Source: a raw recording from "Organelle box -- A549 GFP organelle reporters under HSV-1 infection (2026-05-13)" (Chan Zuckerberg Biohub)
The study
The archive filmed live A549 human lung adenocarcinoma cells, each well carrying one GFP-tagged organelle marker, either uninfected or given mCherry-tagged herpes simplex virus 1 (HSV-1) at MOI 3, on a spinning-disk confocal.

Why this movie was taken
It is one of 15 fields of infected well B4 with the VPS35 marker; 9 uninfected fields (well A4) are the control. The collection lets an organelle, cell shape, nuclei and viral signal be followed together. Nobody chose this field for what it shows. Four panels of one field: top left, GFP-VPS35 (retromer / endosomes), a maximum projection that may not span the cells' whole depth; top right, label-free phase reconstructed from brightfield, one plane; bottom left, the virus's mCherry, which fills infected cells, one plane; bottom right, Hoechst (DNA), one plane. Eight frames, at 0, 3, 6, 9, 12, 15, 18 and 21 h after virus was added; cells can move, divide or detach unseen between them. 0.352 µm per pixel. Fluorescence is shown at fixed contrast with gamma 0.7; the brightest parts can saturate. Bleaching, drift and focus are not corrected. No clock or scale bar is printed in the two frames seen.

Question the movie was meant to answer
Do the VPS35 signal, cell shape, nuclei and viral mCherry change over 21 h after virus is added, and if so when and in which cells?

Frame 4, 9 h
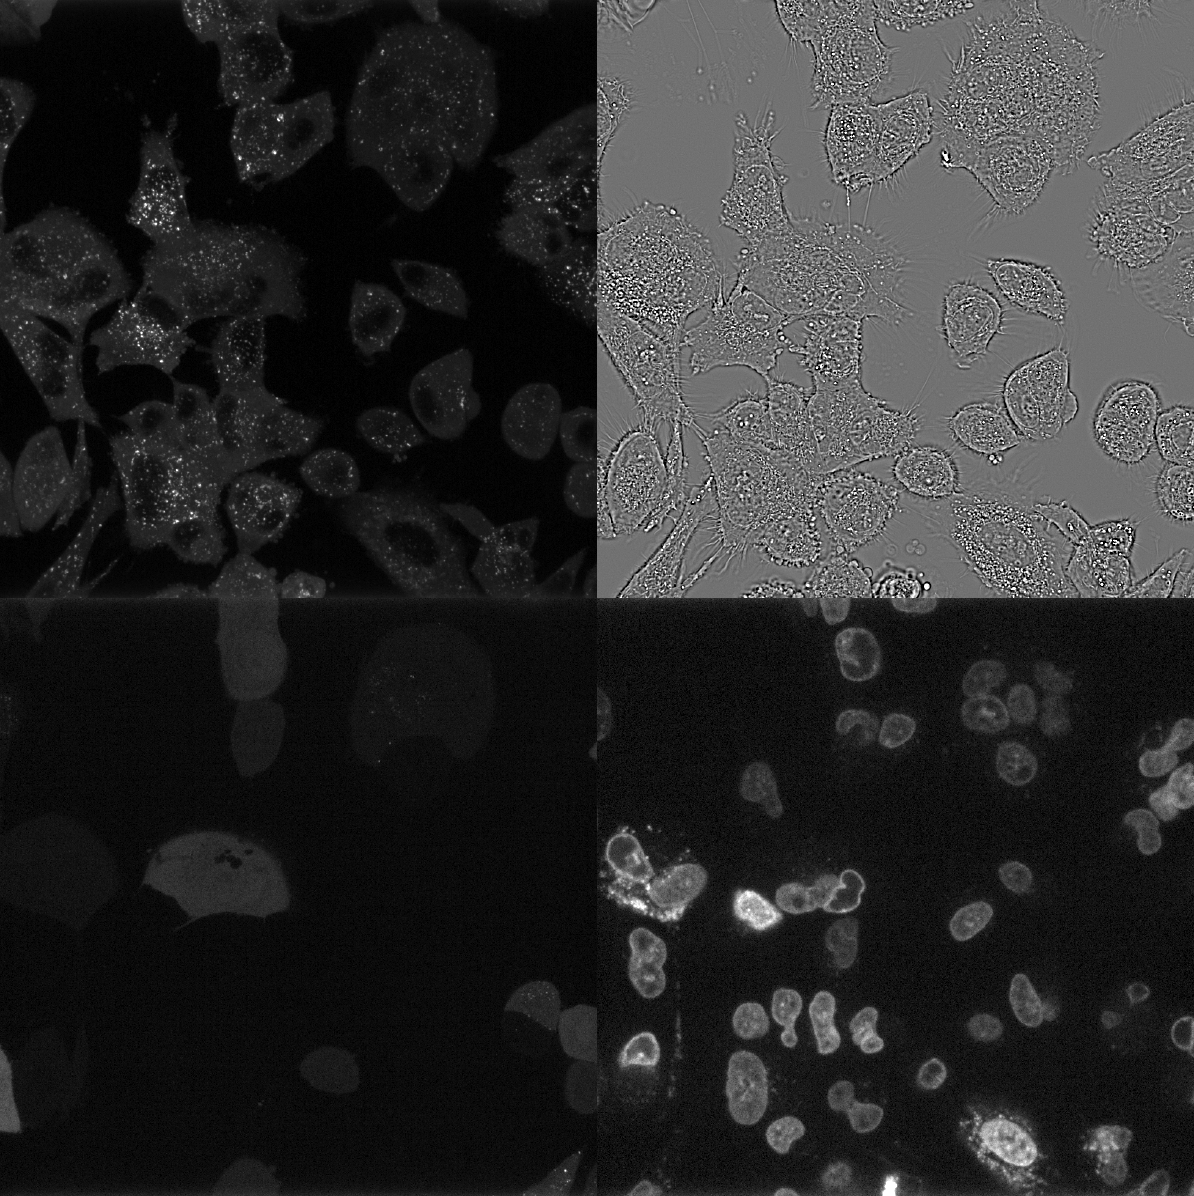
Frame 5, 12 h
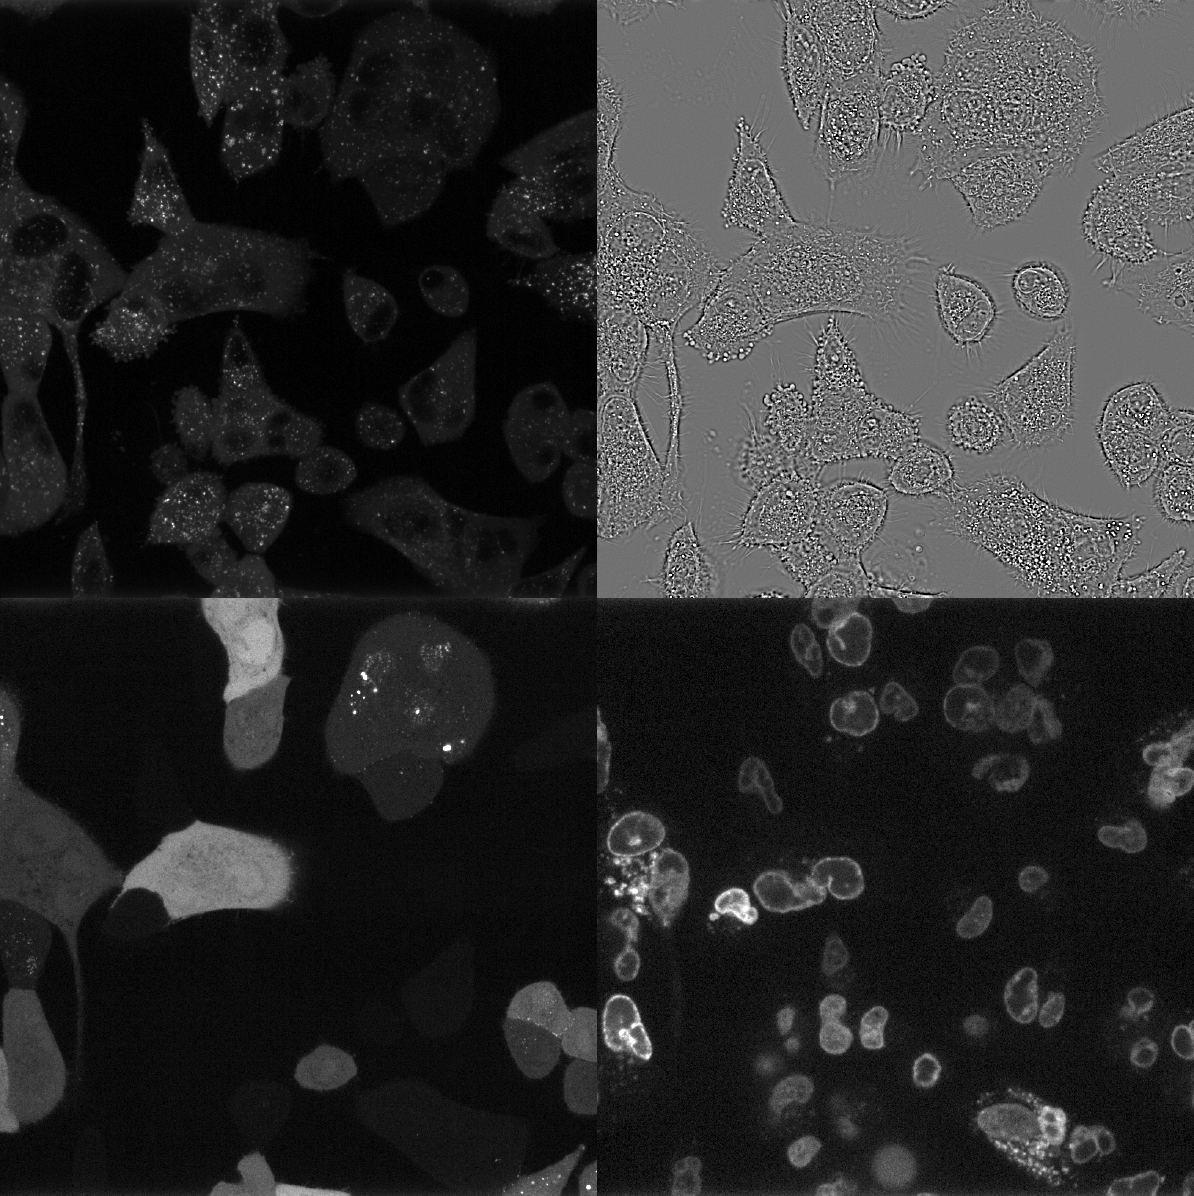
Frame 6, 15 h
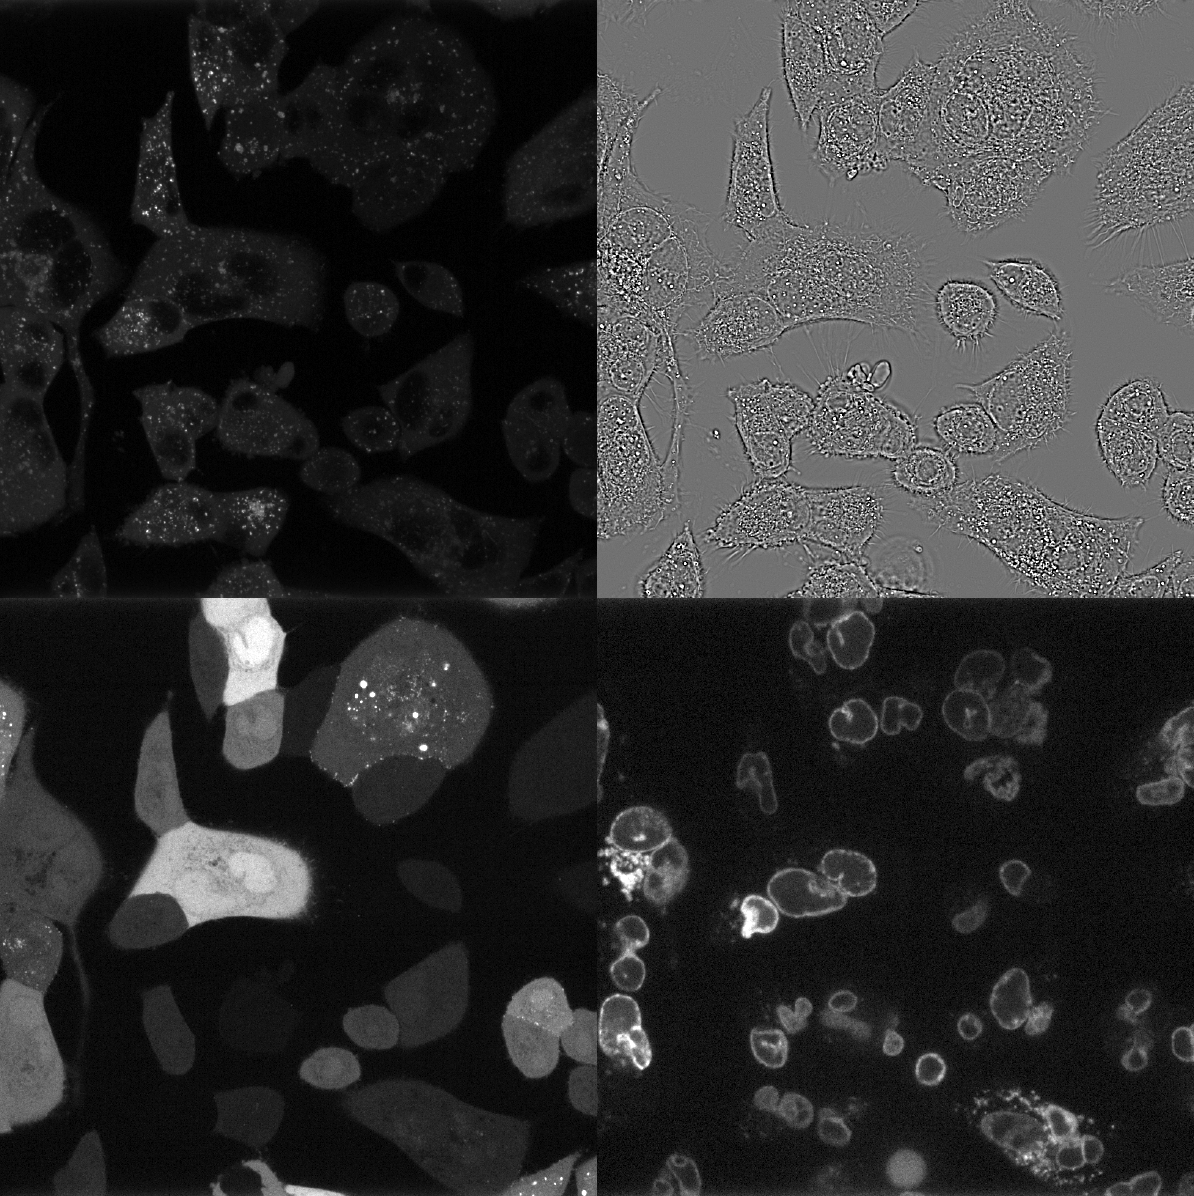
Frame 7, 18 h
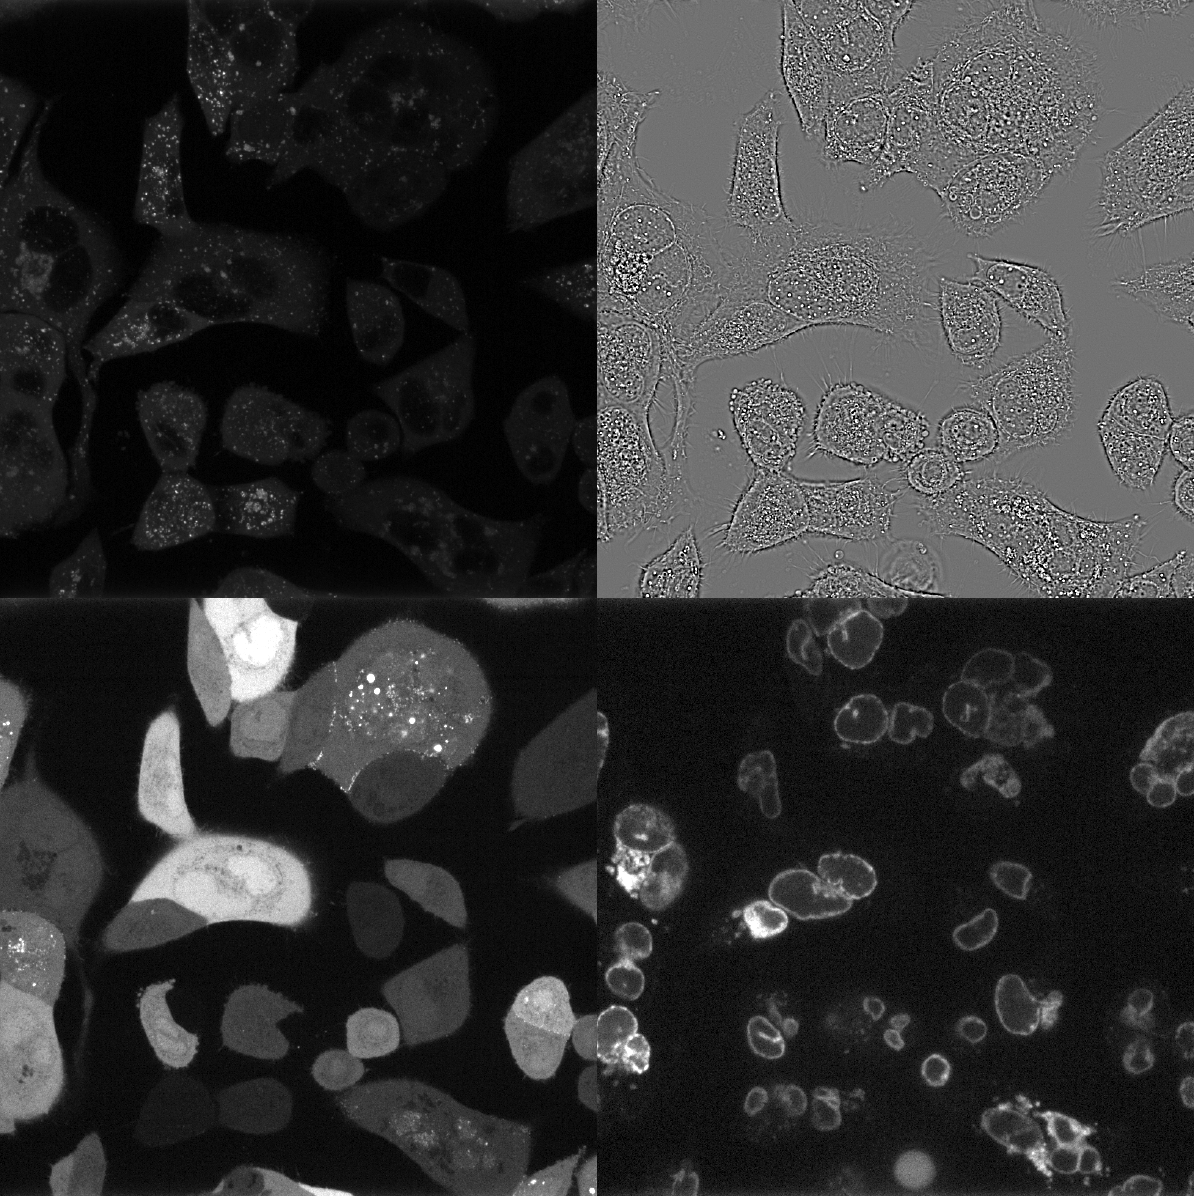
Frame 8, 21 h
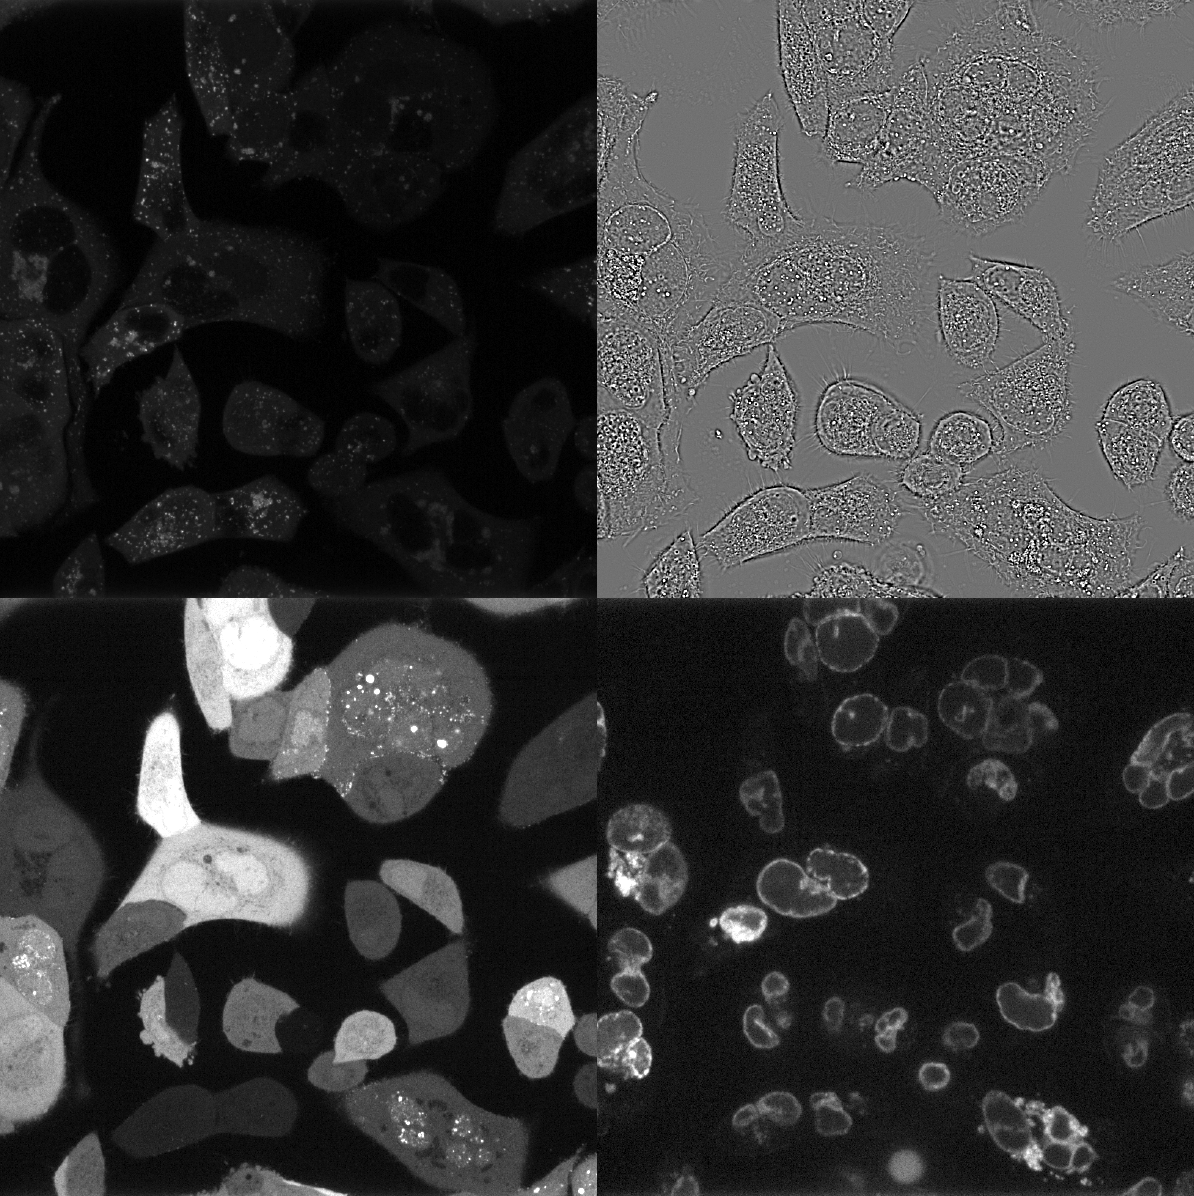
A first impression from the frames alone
MCherry occurs in two forms, speck-rich but dim cells and bright but largely smooth cells. The frames show the multinucleate cell with abundant bright specks over modest diffuse mCherry, while the brighter central and top cells are mostly smooth with bright nuclei. The central cell has two nuclei and no comparable specks, and small rounded right-hand cells do have specks, so nucleus number alone does not explain the split. If the reporter only fills the cell, discrete specks are unexpected. They could be a virion-fused product, a capsid-associated species, aggregates or lysosomal mCherry. Cells may differ in assembly efficiency, or mixed virus genomes may behave differently. Saturation at fixed contrast could hide specks in the brightest cells, but they are also inconspicuous in the central cell at 12 h before it is near saturation.

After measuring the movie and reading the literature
Viral red label: specks only in some cells
In one well of human lung cells given a red-labelled herpes virus, some cells gathered the red label into many bright dots (at least 16 of 90 cells or cell pieces at 21 hours) while others showed none (45 of 90), and how red a cell was did not tell which kind it would be.

The cause of the specks, and of the smooth cells, was not tested: that needs the construct, the stock sequence, capsid staining and full-depth stacks. What can be checked is whether two textures exist and whether brightness separates them.

They exist. At 21 h, of 90 cells or cell pieces in four infected fields of one well, 45 had no detected speck and 27 had three or more. That 27 is an upper count: it includes the central cell, which a brightness-dependent detector and the eye call smooth. With a stricter bar, 16 of 90 are clearly specky. The one uninfected field opened has none.

Brightness does not separate them. The first reader's 'speck-rich but dim, bright but smooth' fails: correlations of diffuse level with speck density are +0.28 or, with a flawed detector, near zero. The positive value is inflated by noise. Four of the 16 clear cases are bright, and many smooth cells are dim.

Of eight cells followed from 9 h, picked by eye, four became specky (27-91 specks at 21 h). Four judgeable smooth ones, already red at 9 h, still counted 0-2 at 21 h, after up to 9 at earlier times. The central cell and a field 7 cell share nearly the same brightness course, yet end at 2 and 27. Injected spots were recovered 92% of the time in the central cell but never in the saturated top cell, which cannot be judged. Fainter specks are not excluded: a loose detector found 16-48 low-contrast peaks in the central cell at 12-21 h. Time since onset alone does not fit, though onset is known only to 3 h.

Bright specks begin in nuclei: 15 of 15 at 9 h, 60 of 71 at 12 h, 192 of 309 at 21 h. Against this, all specks together are not nuclear-enriched, and fall below expectation from 12 h. Overlap with VPS35 is near chance, with a small excess late (19.1 against 15.2% at 21 h), and compares a projection with one plane.

I infer a tag on a capsid-associated protein such as VP26, whose fusions form nuclear puncta or aggregates. The record says only that mCherry fills infected cells. Smooth cells may lack visible assembly, or carry differing genomes or free mCherry.

The nearest paper opened is Nagel et al. 2012 (PMC3432071), on nuclear aggregates of tagged VP26. What remains new is a tally and short tracking of specky beside smooth cells in A549. mCherry is one plane, so projection did not make the pattern; size reduction, clipping and plane choice could hide specks. Fields share one well, so this is one replicate.

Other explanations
1. Time since onset. Seen against it as sole cause: 4 judgeable smooth cells already above background at 9 h still have 0-2 strict counts at 21 h; the lower-right cell, 13 at 9 h, has 35 by 18 h. Onset is known only to 3 h. In specky cells other than field 9, counts rise after onset, which fits a time component. 7% as sole cause.
2. Saturation. Makes the top cell and cells above 800 untestable; rejected for 450-unit spots in the central cell. 3% for the whole split.
3. Single plane. Not testable: no mCherry stack. Central-cell nuclei are in the Hoechst plane yet smooth. 8%.
4. Endosome/lysosome mCherry. GFP-VPS35 above 1.5x local at 14.8-19.1% of specks against 14.6-16.8% of ring pixels; small excess at 15 h (17.5 v 15.1) and 21 h (19.1 v 15.2). So no strong overlap, but GFP is a projection and mCherry one plane, and LAMP1 was not tested. 12%.
5. Tag-driven aggregates rather than capsids: sub-case of the main reading; Nagel et al. report tagged-VP26 nuclear aggregates often lacking capsids. About 40% for the large bodies.
6. Nucleus number. Multinucleate cells occur in both classes (a check: upper and lower right specky, left edge and central smooth). 3%.
7. Mixed stock or free mCherry. About 30%; no sequence. At MOI 3 most cells should receive more than one genome, which would blur it unless few are expressed.

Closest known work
Nearest, PMC3432071 (opened in passages): Nagel et al. 2012, HSV-1 with fluorescent VP26; nuclear aggregates depend on tag, position, cell type and progression of infection, and often lack capsids; mRFP-VP26 had the lowest tendency. Same: nuclear bodies with a viral fluorescent tag. Left as new: only the side-by-side tally and tracking of specky and smooth cells in A549; the construct here is unknown.
PMC12716837 (opened in passages): eYFP-VP26/gM-mCherry HSV-1; nuclear capsid puncta, particles between cells, cells at different assembly stages at 16 h. Same: positions. Differs: U2OS, snapshot.
PMC7948757 (opened in passages): HSV-1 reporters; great variation of stage at each time; VP26-eYFP egress live at MOI 3. Differs: no long-lasting smooth class in passages read.
PMC6570482 (opened in passages): large cell-to-cell variation and abortive HSV-1 infection. Differs: no capsid form.
PMC5977239 (opened in passages): VP26-mNeonGreen HSV-2 without aggregation.
PMC4431828 (abstract only): VZV with GFP, diffuse filling plus capsid puncta in axons.

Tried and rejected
- A check: per-cell noise threshold missed dense specks and failed its injection control (hit about 0 in bright cells). Its null correlations are reported, not relied on.
- A check: fixed threshold passes injection but overcounts in bright cells; it calls the central cell specky (5). Its 27 of 90 is therefore an upper count, 16 of 90 a stricter one.
- A check: loose threshold, 16-48 peaks in the central cell at 12-21 h, low excess.
- A check: brightness-dependent threshold; it demands more contrast in bright cells, so faint specks in smooth bright cells could be missed. It was not itself given an injection control.
- 'All specks are nuclear' and 'dim have specks, bright do not': rejected.
- Could processing make it? mCherry is one plane, so projection cannot. Size reduction, gamma and 8-bit clipping can hide small or faint specks in smooth cells, but are unlikely to create dozens of persistent ones in some cells and none in neighbours or the control. Excerpting: the tracked cells were hand-picked; the 90-cell tally was not picked by texture, though a few poorly segmented cells were skipped.
- Checks returned nothing; a check errored; not used. Segmentation was over-split and merged by hand.

